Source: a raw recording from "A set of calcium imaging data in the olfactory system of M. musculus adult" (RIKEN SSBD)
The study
In vivo two-photon GCaMP imaging of sensory neuron cell bodies, their axon terminals in glomeruli, and mitral/tufted cells, comparing activity during different kinds of nasal airflow and during odors at several dilutions.

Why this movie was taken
It is one trial of a series pairing odors (valeraldehyde, benzaldehyde) with continuous or periodic airflow, and was not chosen for what it shows. Here: olfactory bulb, mitral/tufted cells (dendrites in glomeruli, inferred), valeraldehyde 1:100, continuous airflow in place of sniff pulses (both inferred from file labels); the odor itself may be pulsed. GCaMP (variant not recorded) brightens when calcium rises. Both panels show the same 509 x 24 µm strip, 0.66 µm per pixel, enlarged 3x. Top: fluorescence, gray, fixed contrast. Bottom: dF/F against the mean of 47-52 s, blurred: black no change, red +30%, yellow +80%, white +150% or more, blue -25%, cyan -50%. 207 frames, 0.106 s apart, each the mean of 3 scans, cover 47.0-68.8 s of a 76 s recording. Stimulus times are not recorded; onset near 54 s is inferred from sampled trials of the series. No motion or bleaching correction; detector offset not subtracted.

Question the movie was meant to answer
Does fluorescence change around the presumed odor time under continuous airflow, and if so where, when and with what time course?

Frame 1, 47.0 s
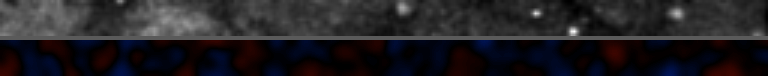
Mitral and tufted cells, the output neurons of the olfactory bulb, carry GCaMP here, and the strip probably crosses their apical dendrites where these branch into tufts inside glomeruli. In the mouse, sensory neurons expressing the same odorant receptor converge on a few glomeruli and release glutamate onto these tufts. Spikes and synaptic currents then let calcium in, while periglomerular, short-axon and granule cells restrain or synchronise the output. Sniffing normally delivers odor in pulses and also drives sensory neurons mechanically, so bulbar activity tends to follow the breath. Continuous airflow should remove most of that rhythm, and the trial asks what valeraldehyde then evokes: excitation, inhibition or both, and in which glomeruli.

At 47.0 s, about 7 s before the presumed odor, the network looks to be at baseline. Two broad patches of brighter resting GCaMP near one end are probably dense dendritic neuropil in glomeruli; the few compact bright spots elsewhere could be thick dendrites cut across, small somata or cells with abundant indicator. Resting brightness mixes expression with calcium, so it does not mark activity. Against baseline, the tissue shows only weak, patchy rises and falls that respect no glomerular outline, as expected from noise, though sparse spontaneous firing could hide within it.

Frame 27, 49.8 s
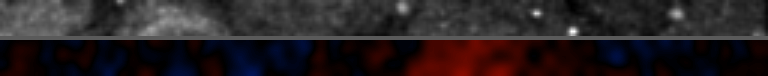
Before the presumed odor, the mitral/tufted network is already active in glomerulus-sized units. A stretch of dim neuropil about 70 µm wide lifts weakly near 49.3 s, returns to baseline, and then jumps at 49.8 s by about 10%, fairly evenly, ending sharply at a dark gap beside a compact bright spot. Its neighbour across the gap rose by about 7% at 47.9-48.0 s and is otherwise near baseline, so the two units fluctuate at different times. The two brighter patches show no comparable rise at 49.8 s.

Tufts sharing a glomerulus probably burst together: in slices, external tufted cells burst intrinsically, and gap junctions and glutamate spillover synchronise their partners. Residual airflow-driven input is also possible. Tissue movement fits less well, since the bright spots hold their positions. The first note's noise-like baseline therefore needs revising: some spontaneous activity is present, though only two or three times the noise, and the 47-52 s reference includes it.

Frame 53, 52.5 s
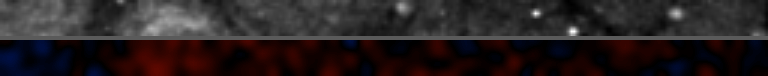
Mitral/tufted activity is still spontaneous and shifts from one glomerular unit to another before the presumed odor. The unit that was elevated at 49.8 s is back at baseline by 50.0 s. Such a quick fall suggests that a brief burst ended and calcium was cleared, rather than a sustained drive. Its dips of about 4% at 51.1 and 52.1 s need not mean inhibition: they barely exceed the noise, and the reference mean includes its own burst.

The inner of the two brighter patches, quiet during that burst, rises weakly at 50.7 s, has fallen by 51.1 s, then rises again by 52.1 s and is still up about 7% at 52.5 s. The outer patch does not follow. This staggered timing favours separate bursting within each glomerulus over one airflow-locked input shared by all, though the rises are so small that weak local input or noise could contribute. An odor response will have to outlast or exceed these fluctuations.

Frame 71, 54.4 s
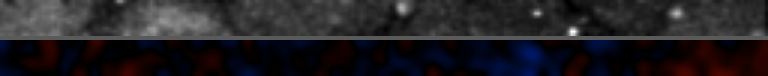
Around the presumed odor onset, the mitral/tufted network shows no response that stands out from its spontaneous fluctuations. The inner bright patch loses its rise at 52.8 s, regains about 5% at 52.9-53.3 s and is at baseline by 53.5 s. The outer patch is up about 5% at 53.5 s and down about 4% at 54.0-54.1 s, while the unit beside the gap lifts briefly at 53.6 s. Most of these units rise and fall independently, which keeps local activity within each glomerulus plausible, but changes of this size are only about twice the noise.

At 54.4 s the far neuropil is up only about 3%, no more than it has been several times already, so it does not count as an odor response. The dip between the middle units at 54.4 s is equally small, and a compact spot within it also dims, so noise or a slight local focus change is as likely as inhibition. Valeraldehyde may not yet have reached the epithelium.

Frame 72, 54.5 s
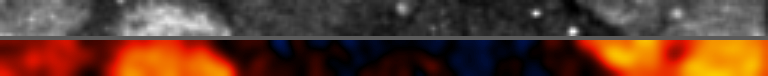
Mitral/tufted tufts in several glomeruli are now driven together, very probably by valeraldehyde, as calcium jumps within a single 0.1 s step. Both resting-bright patches respond, the inner (about +45%) more than the outer (about +20%). At the opposite end two dim units rise about 55-65%, partly separated near a compact spot. The neuropil between these ends stays near baseline, its slight dips no larger than earlier ones.

Such simultaneous recruitment of distant units suggests a sharp odor front exciting several receptor types at once, as expected at 1:100. Glutamate from sensory axons probably fires the tufts, with external tufted cells amplifying the input. The units do not start equally: the inner patch is already further along than the outer, so its receptor input is not intrinsically slow. Movement cannot explain the jump, since the compact spots hold their positions and the rise stops at glomerular borders.

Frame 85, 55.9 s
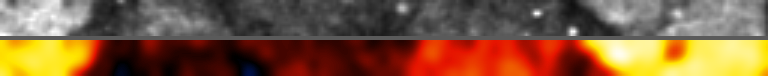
Valeraldehyde now drives the mitral/tufted tufts in surges rather than a steady plateau. Both bright glomeruli and the two far units peak together at 54.7 s, at about +85 to +115%, and the outer and far units have fallen sharply by 55.0 s. They surge again at 55.3-55.4 s, wane by 55.6-55.7 s and are high at 55.9 s, roughly 0.6 s apart. Residual breathing, odor pulsing or inhibitory feedback could pace this; the shared timing favours common input.

The inner glomerulus diverges: it falls later than the outer after the first peak, regains only about +35% at 55.5 s as the outer declines, and is nearly at baseline by 55.9 s. It has lost two-thirds of its first peak within one cycle, probably because its receptor input adapts or inhibition builds up. In other mice, glutamate release onto mitral/tufted tufts often adapts like this at high odor concentration (PMC8059884). The unit beside the gap, silent at 54.5 s, joins from 54.6 s and then surges too, between about +10 and +35%. The neuropil beyond the inner glomerulus also rises weakly, to about +15%, in each surge.

One compact spot dims at 55.3 s, but the others do not, so a general focus shift is unlikely. Such rapid, large, repeated declines show how fast this signal can really fall.

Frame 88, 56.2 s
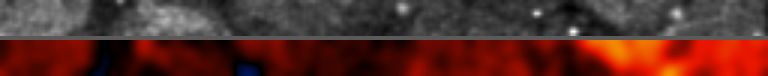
Mitral/tufted tufts now end a third surge, and the glomeruli follow it with different delays. The outer bright glomerulus, still about +80% at 56.0 s, drops to about +13% by 56.2 s. The inner one, near baseline at 55.9 s, jumps to about +35% at 56.0 s, holds most of this at 56.1 s and then falls. The far units decline proportionally less, to roughly +30-40%, while the unit beside the gap sinks toward +15%.

The inner glomerulus also rose late in the previous cycle, near 55.5 s, so its quiet at 55.9 s was a trough. It nevertheless reaches only a third of its first peak, for the second cycle running, so real adaptation or inhibition probably accompanies the delay. In the first surge it fired as early as its neighbour, so the lag has developed during the odor. Adapted receptor input that takes longer to reach threshold, or inhibition that delays firing, could produce both changes. Peaks roughly 0.6 s apart would fit residual breathing or odor pulsing. Tissue movement contributes little, since structures stay in place.

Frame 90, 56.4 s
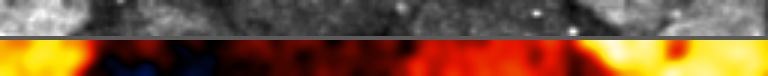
Mitral/tufted tufts enter a fourth surge, and the glomeruli again split by timing. The outer bright glomerulus climbs from about +13% to +30% and then nearly +80% in two 0.1 s steps, while the far units, which never returned to baseline, rise with it to about +105%. The unit beside the gap stays low at 56.3 s and joins only at 56.4 s, at about +30%. The inner glomerulus meanwhile sinks to baseline, so it is in a trough while its neighbour fires, as in the last cycle.

A fourth surge about 0.6 s after the third establishes a regular common drive. Odor pulsing is its most probable source: in companion trials from this series, labelled continuous airflow, benzaldehyde and valeraldehyde responses surge at the same 0.6 s interval and at nearly the same times, which free breathing or feedback within the bulb would hardly reproduce. Slower input or lateral inhibition could still delay the inner glomerulus. The tissue shows no movement at this rhythm, so focus shifts do not create it.

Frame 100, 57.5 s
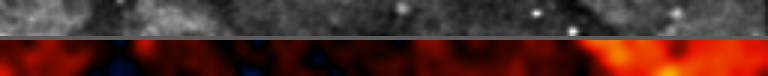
Mitral/tufted tufts complete the fourth surge and pass through a fifth, but the glomeruli no longer take part equally. The outer bright glomerulus peaks near +90% at 56.5 s. The inner one climbs from baseline to about +30% only at 56.6 s, while the outer has slipped to about +70%; all units then reach a trough at 56.8 s, and the outer and far ones are recovering by 56.9 s. By 57.2 s the outer and far units are again near +85 to +110%, so surges remain about 0.6 s apart. The inner glomerulus rises too but stays high at 57.3 s, after the outer has begun to fall.

Because both bright glomeruli are elevated together at 56.6 and 57.2 s, delayed input or firing explains the lag better than the alternating inhibition suggested earlier. The unit beside the gap reached about +45% in the fourth surge but only +20% in the fifth, probably from adaptation or local inhibition. By 57.5 s only the far units stay clearly elevated, at about +35-40%, perhaps because drive persists or calcium clears more slowly there.

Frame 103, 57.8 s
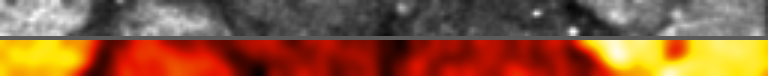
Mitral/tufted tufts enter a sixth surge, about 0.6 s after the fifth, and the glomeruli join in steps. The outer bright glomerulus and the far units jump together at 57.6 s and reach about +80% and +105% by 57.7 s, so common drive still refills them without obvious fatigue. The unit beside the gap follows more gradually, to only about +20% at 57.7 s, keeping its weaker response. The inner glomerulus stays near baseline until 57.8 s, then leaps to about +35%.

The inner glomerulus has lagged by nearly 0.2 s in every surge since the second, but not in the first. A repeatable delay followed by a steep rise suggests that its tufts fire late once the odor has been present for a cycle, probably because adapted receptor input builds slowly or inhibition holds them below threshold.

The neuropil between the two ends also rises at 57.8 s, by about 15-20%. It has done so weakly in each surge, peaking after the outer glomerulus, so this is a recurring late signal rather than a flicker. Weak recruitment of that neuropil is possible, but dark gaps between units brighten by similar amounts, so out-of-focus signal could explain much of it.

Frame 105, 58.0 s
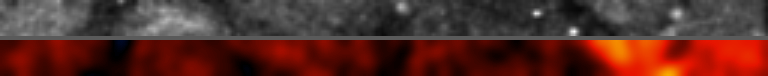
Mitral/tufted tufts end the sixth surge, each glomerulus shutting off on its own schedule. The outer bright glomerulus halves from about +80% to +35-40% in one 0.1 s step and is near +10% by 58.0 s, whereas the inner one, which fired late, holds about +30-35% at 57.9 s before falling. Its drive therefore seems shifted later rather than simply cut short, which fits the delayed-firing idea.

The neuropil just beyond the inner glomerulus also holds about +20-25% at 57.9 s while the unit beside the gap is already fading. Persisting over two time points and following the inner glomerulus, this looks more like weak, late recruitment than a movement flicker, although out-of-focus signal remains possible.

The far units keep about +35-55%, a slower proportional decline than the outer glomerulus shows, so lingering receptor drive or slower calcium clearance there is probable. Falls this fast imply that firing stops abruptly between surges, perhaps helped by periglomerular inhibition.

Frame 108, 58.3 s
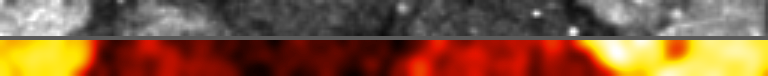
Mitral/tufted tufts enter a seventh surge, about 0.6 s after the sixth, led again by the outer bright glomerulus and the far units. The outer glomerulus climbs from about +10% to +30-35% at 58.1 s and +70-80% at 58.2 s, then slows. The far units start from residual calcium and reach +100-130%. This shared steep rise supports continuing common drive, without obvious fatigue in these glomeruli.

The unit beside the gap is still near baseline at 58.1 s, then rises to about +25-35% by 58.3 s. That at least matches its sixth-surge response, so the adaptation suggested at 57.5 s now looks less likely than cycle-to-cycle variation in drive or inhibition. Its late start may mean weaker input takes longer to fire its tufts.

The inner glomerulus reaches only +15-20%, consistent with its usual lag, though its late jump has not yet appeared. The compact spot among the far units changes much less than the surrounding neuropil, probably because it is a separate, weakly responding structure.

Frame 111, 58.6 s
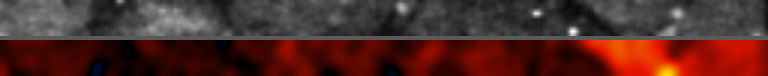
Mitral/tufted tufts end the seventh surge, and the late-firing glomerulus fires as its neighbour is already fading. The inner bright glomerulus jumps from +15-20% at 58.3 s to about +40% at 58.4 s within clear borders, while the outer has begun falling from about +80%. This expected late jump, again about 0.2 s behind the outer's rise, supports slow receptor input or early inhibition delaying its tufts. It lasts only about one time point and both glomeruli are near +10% by 58.6 s, so a shared end of drive or later inhibition probably cuts it short.

The unit beside the gap holds about +25-30% through 58.5 s, then weakens. The far units keep roughly +30-45%, their usual slow decline. A small bright process at their border stays near +75% while the surrounding tufts dim. It may be a thicker dendrite, whose larger volume clears calcium slowly, although slight movement of a bright structure could give the same result.

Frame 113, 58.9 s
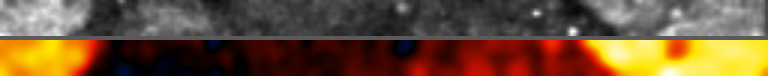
Mitral/tufted tufts enter an eighth surge, about 0.6 s after the seventh began, so valeraldehyde's rhythmic drive continues with stable timing. The outer bright glomerulus climbs from about +10% to +40% at 58.7 s and +70-80% at 58.9 s, much as in the last cycle, with little sign of receptor adaptation. The far units gain most of their rise in the first step, from about +35% to +80-100%, and then slow toward +110-130%. They may receive stronger or earlier input; alternatively, residual calcium may let GCaMP respond more steeply to new influx.

The inner glomerulus stays at baseline or slightly below, with patchy dips no larger than earlier fluctuations. Its silence while the outer fires fits its usual delay, but does not show whether inhibition or slow receptor input causes it. The unit beside the gap rises only to about +20-30%, patchily, so its tufts again respond weakly. The sharp glomerular borders argue against a general focus shift.

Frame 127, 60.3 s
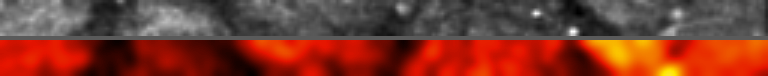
Mitral/tufted tufts finish the eighth surge and pass through a ninth and tenth, still about 0.6 s apart, as the outer bright glomerulus and far units refill to about +75-80% and about +100% near 59.5 and 60.1 s. These peaks are only about 5-15% lower than in the first surge, so valeraldehyde drive there fatigues very little. The inner glomerulus keeps its late phase: it is up about 20% at 59.1 s as the outer fades, near baseline at 59.4 s as the outer rises, and about +25% by 59.6 s. In the tenth surge it reaches about +30% at 60.2 s, again after the outer has peaked, and is halved by 60.3 s.

The dim neuropil beyond the inner glomerulus now responds more strongly. It rises late at 59.1 s (about +13%), then jumps to about +25-30% at 60.2-60.3 s, well above the gap next to it, while the outer and far units are falling. Its clear edge toward the inner glomerulus favours a separate, late-firing glomerulus over out-of-focus signal, and in companion benzaldehyde trials the same stretch responds vigorously as a unit of its own. Weaker receptor input or release from inhibition could delay it here.

The unit beside the gap surges to about +40% at 60.2 s, its strongest since the fourth cycle. It falls to about +10% before each surge, as it has since the second, so calcium is not accumulating there.

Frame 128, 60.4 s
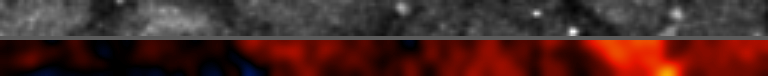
Mitral/tufted tufts end the tenth surge, and every glomerulus loses calcium signal together, probably because valeraldehyde drive has lapsed between pulses. The outer bright glomerulus drops from about +30% to near baseline in one 0.1 s step, and the inner one falls back to baseline, with dips too patchy to show inhibition.

The late-firing neuropil beyond the inner glomerulus falls from about +25% to +10%, so its jump was brief. Its late start but shared ending resembles the inner glomerulus in the seventh surge, and suggests that it fires only in the last part of each drive period. The unit beside the gap also fades, to about +13%.

The two far units separate here as in earlier troughs: the one nearer the gap holds about +35%, the outermost only about +18%. They are probably different glomeruli with unequal lingering receptor drive or calcium clearance. The bright process at their border again stays highest, near +60%, consistent with slow clearance in a thicker dendrite.

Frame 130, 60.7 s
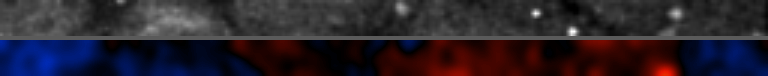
Mitral/tufted tufts miss the next surge, so valeraldehyde drive has probably ended about 6 s after onset, after ten pulses. The outer bright glomerulus and far units should be refilling by about 60.6 s, yet they keep losing calcium; the fall at 60.4 s now looks more like the end of the response than the pause between pulses I suggested.

The outer glomerulus drops below its pre-odor level by 60.5 s and reaches about -12% at 60.7 s, whereas its troughs between surges never went below about +8%. The outermost far unit also dips, to about -7%; the inner glomerulus is within noise of baseline. Tufts in the dipping units probably fall silent through lingering granule or periglomerular inhibition, afterhyperpolarization or a fall in receptor input, which would remove spontaneous calcium included in the reference. Bleaching is too gradual to explain this step, and steady compact spots argue against a large focus shift.

The far unit nearer the gap falls from about +35% to +6%, and the unit beside the gap keeps only about +7%. The bright border process stays highest, near +30%, again consistent with slow clearance.

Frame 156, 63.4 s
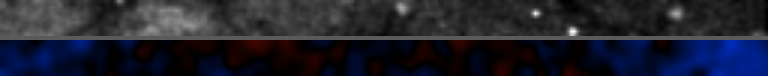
Valeraldehyde drive has ended, and the most strongly driven mitral/tufted tufts now sit below their pre-odor calcium level. The outermost far unit sinks to about -15% by 61.1 s and -17% near 61.3 s, and is still about -13% at 63.4 s. The far unit nearer the gap dips to about -6%. The outer bright glomerulus recovers only partly, from about -13% to -6%, while the inner one and the middle neuropil stay around baseline.

An undershoot lasting over 2 s in the best responders probably means that spontaneous firing is suppressed, by afterhyperpolarization, lingering inhibition or depressed receptor input. In other mice, suppressed mitral/tufted calcium was nearly always accompanied by reduced glutamate input (PMC8059884), which favours the last. Bleaching or drift is unlikely: the undershoot recurs in a second valeraldehyde trial, but these units show none after benzaldehyde, which hardly excites them.

The unit beside the gap bursts again, by about 12% at 61.8-61.9 s, with the outline it had at 49.8 s, and flickers near 62.2 and 63.2 s. Spontaneous activity therefore continues in a neighbouring glomerulus while the best responders are quiet. The bright border process loses its excess by 61.1 s. With no surge resuming, airflow alone does not visibly drive these tufts; the rhythm needed odor.

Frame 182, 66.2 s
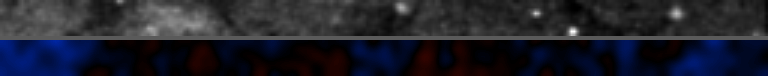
The most strongly driven mitral/tufted tufts recover unequally, about 5 s after the valeraldehyde drive ended. The outermost far unit eases steadily from about -13% at 63.4 s to -10% near 65 s and about -5% at 66.2 s. Its return probably means that spontaneous firing is resuming as inhibition or receptor-terminal depression wears off. Such recovery argues against bleaching as the main cause there.

The outer bright glomerulus does not follow, staying at about -6 to -7% with brief dips to -10%, so the partial recovery noted at 63.4 s has stalled. Its tufts probably remain suppressed longer.

The middle neuropil stays within about 4% of baseline, apart from small patches no larger than the pre-odor noise, and no rhythmic surge returns.

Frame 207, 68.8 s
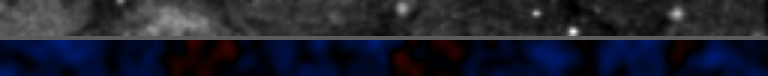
Mitral and tufted tufts stay without rhythmic drive to the end of the movie, about 8 s after the valeraldehyde response ended, and the strongest responders still rest slightly below their pre-odor level. The outermost far unit wavers between about -5 and -10% until 68.0 s, then settles near -5% by 68.8 s. Its slow recovery continues beneath fluctuations of a few percent. The outer bright glomerulus shows no such trend and remains about 6-7% below its pre-odor level, and the far unit nearer the gap about 5% below.

Spontaneous firing probably returns slowly as inhibition or receptor-terminal depression wears off, at a different pace in each glomerulus. A general loss of signal is unlikely to account for these deficits: the middle units rest within about 1% of baseline, and after benzaldehyde in companion trials the outer and far units end near theirs.

The middle neuropil flickers by a few percent, with a brief rise of about 6% in the unit beside the gap at 67.8 s, much like the pre-odor noise and spontaneous activity. Continuous airflow alone still evokes no visible rhythm.

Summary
Mitral and tufted cells receive glutamate from sensory axons on dendritic tufts in glomeruli, while local interneurons restrain their output. From 47 to 54.4 s, their calcium showed only weak, irregular fluctuations of up to about 10%, probably spontaneous activity mixed with noise. At 54.5 s several glomeruli rose together within one 0.1 s step, almost certainly driven by valeraldehyde. Ten surges followed, 0.60 s apart, the last peaking at about 60.1 s. The outer bright glomerulus repeatedly reached about +80% and the two far units about +100-115%, declining only about 5-15% across the train. The inner glomerulus fired with the others in the first surge, at about +100%, but then lost two-thirds of its response and lagged by nearly 0.2 s. The unit beside the gap varied between about +20 and +45%. The neuropil beyond the inner glomerulus rose weakly and late in every surge, perhaps partly through out-of-focus signal, and clearly only in the last. Drive lapsed at 60.4 s and the next expected surge was missing by 60.7 s. The strongest responders then fell to about -13 to -17%, and still sat about 5-7% below their pre-odor level at the end. The unit beside the gap burst spontaneously at 49.8 s and again at 61.9 s.

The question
The movie largely answers this. Fluorescence clearly rises at 54.5 s, near the presumed onset, in both bright glomeruli and both far units, with the unit beside the gap joining from 54.6 s. The response is rhythmic, lasts about 6 s and ends at 60.4-60.7 s, with a shallow undershoot afterwards. The frames at 55.9 s (surge), 58.0 s (trough), 60.3 s (late recruitment) and 68.8 s (after) show where and how it varies. A second trial with the same labels repeats all but the stronger late recruitment. In trials labelled periodic airflow, the bright glomeruli and the outermost far unit already pulse every 0.6 s before odor; here they do not, so continuous airflow does remove the airflow rhythm. Without recorded stimulus times, latency stays unknown. Without offset subtraction, amplitudes are approximate; tissue movement was only about 0.1 µm.

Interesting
1. Odor evoked a rhythm of 1.67 Hz despite presumed continuous airflow, with none visible before or after. Valeraldehyde and benzaldehyde trials share the interval, with surge times agreeing to about 0.2 s, so pulsed odor delivery is the best explanation; free breathing or bulbar feedback would not keep such timing. I am confident of the rhythm and fairly confident of its source. Record odor concentration and nasal pressure to settle it.

2. The inner glomerulus started with its neighbour, then within one cycle became weaker and nearly 0.2 s late. The repeat trial does the same, with a slower loss, whereas in periodic-airflow trials it stays near +80% with almost no lag. Adapted receptor input or inhibition that builds up under continuous flow could explain both changes. I am confident of the lag, less so of the cause. Compare with receptor-terminal imaging and block GABA receptors locally.

3. The strongest responders stayed below baseline for several seconds. The repeat trial shows the same undershoot, but benzaldehyde leaves these units near baseline, so drift and bleaching are unlikely. Depressed receptor input, afterhyperpolarization or lingering inhibition could silence spontaneous firing; in other mice, suppressed mitral/tufted calcium usually came with reduced glutamate input (PMC8059884). My confidence is moderate to high in the undershoot, low in its mechanism. Test with glutamate imaging and electrical recording.

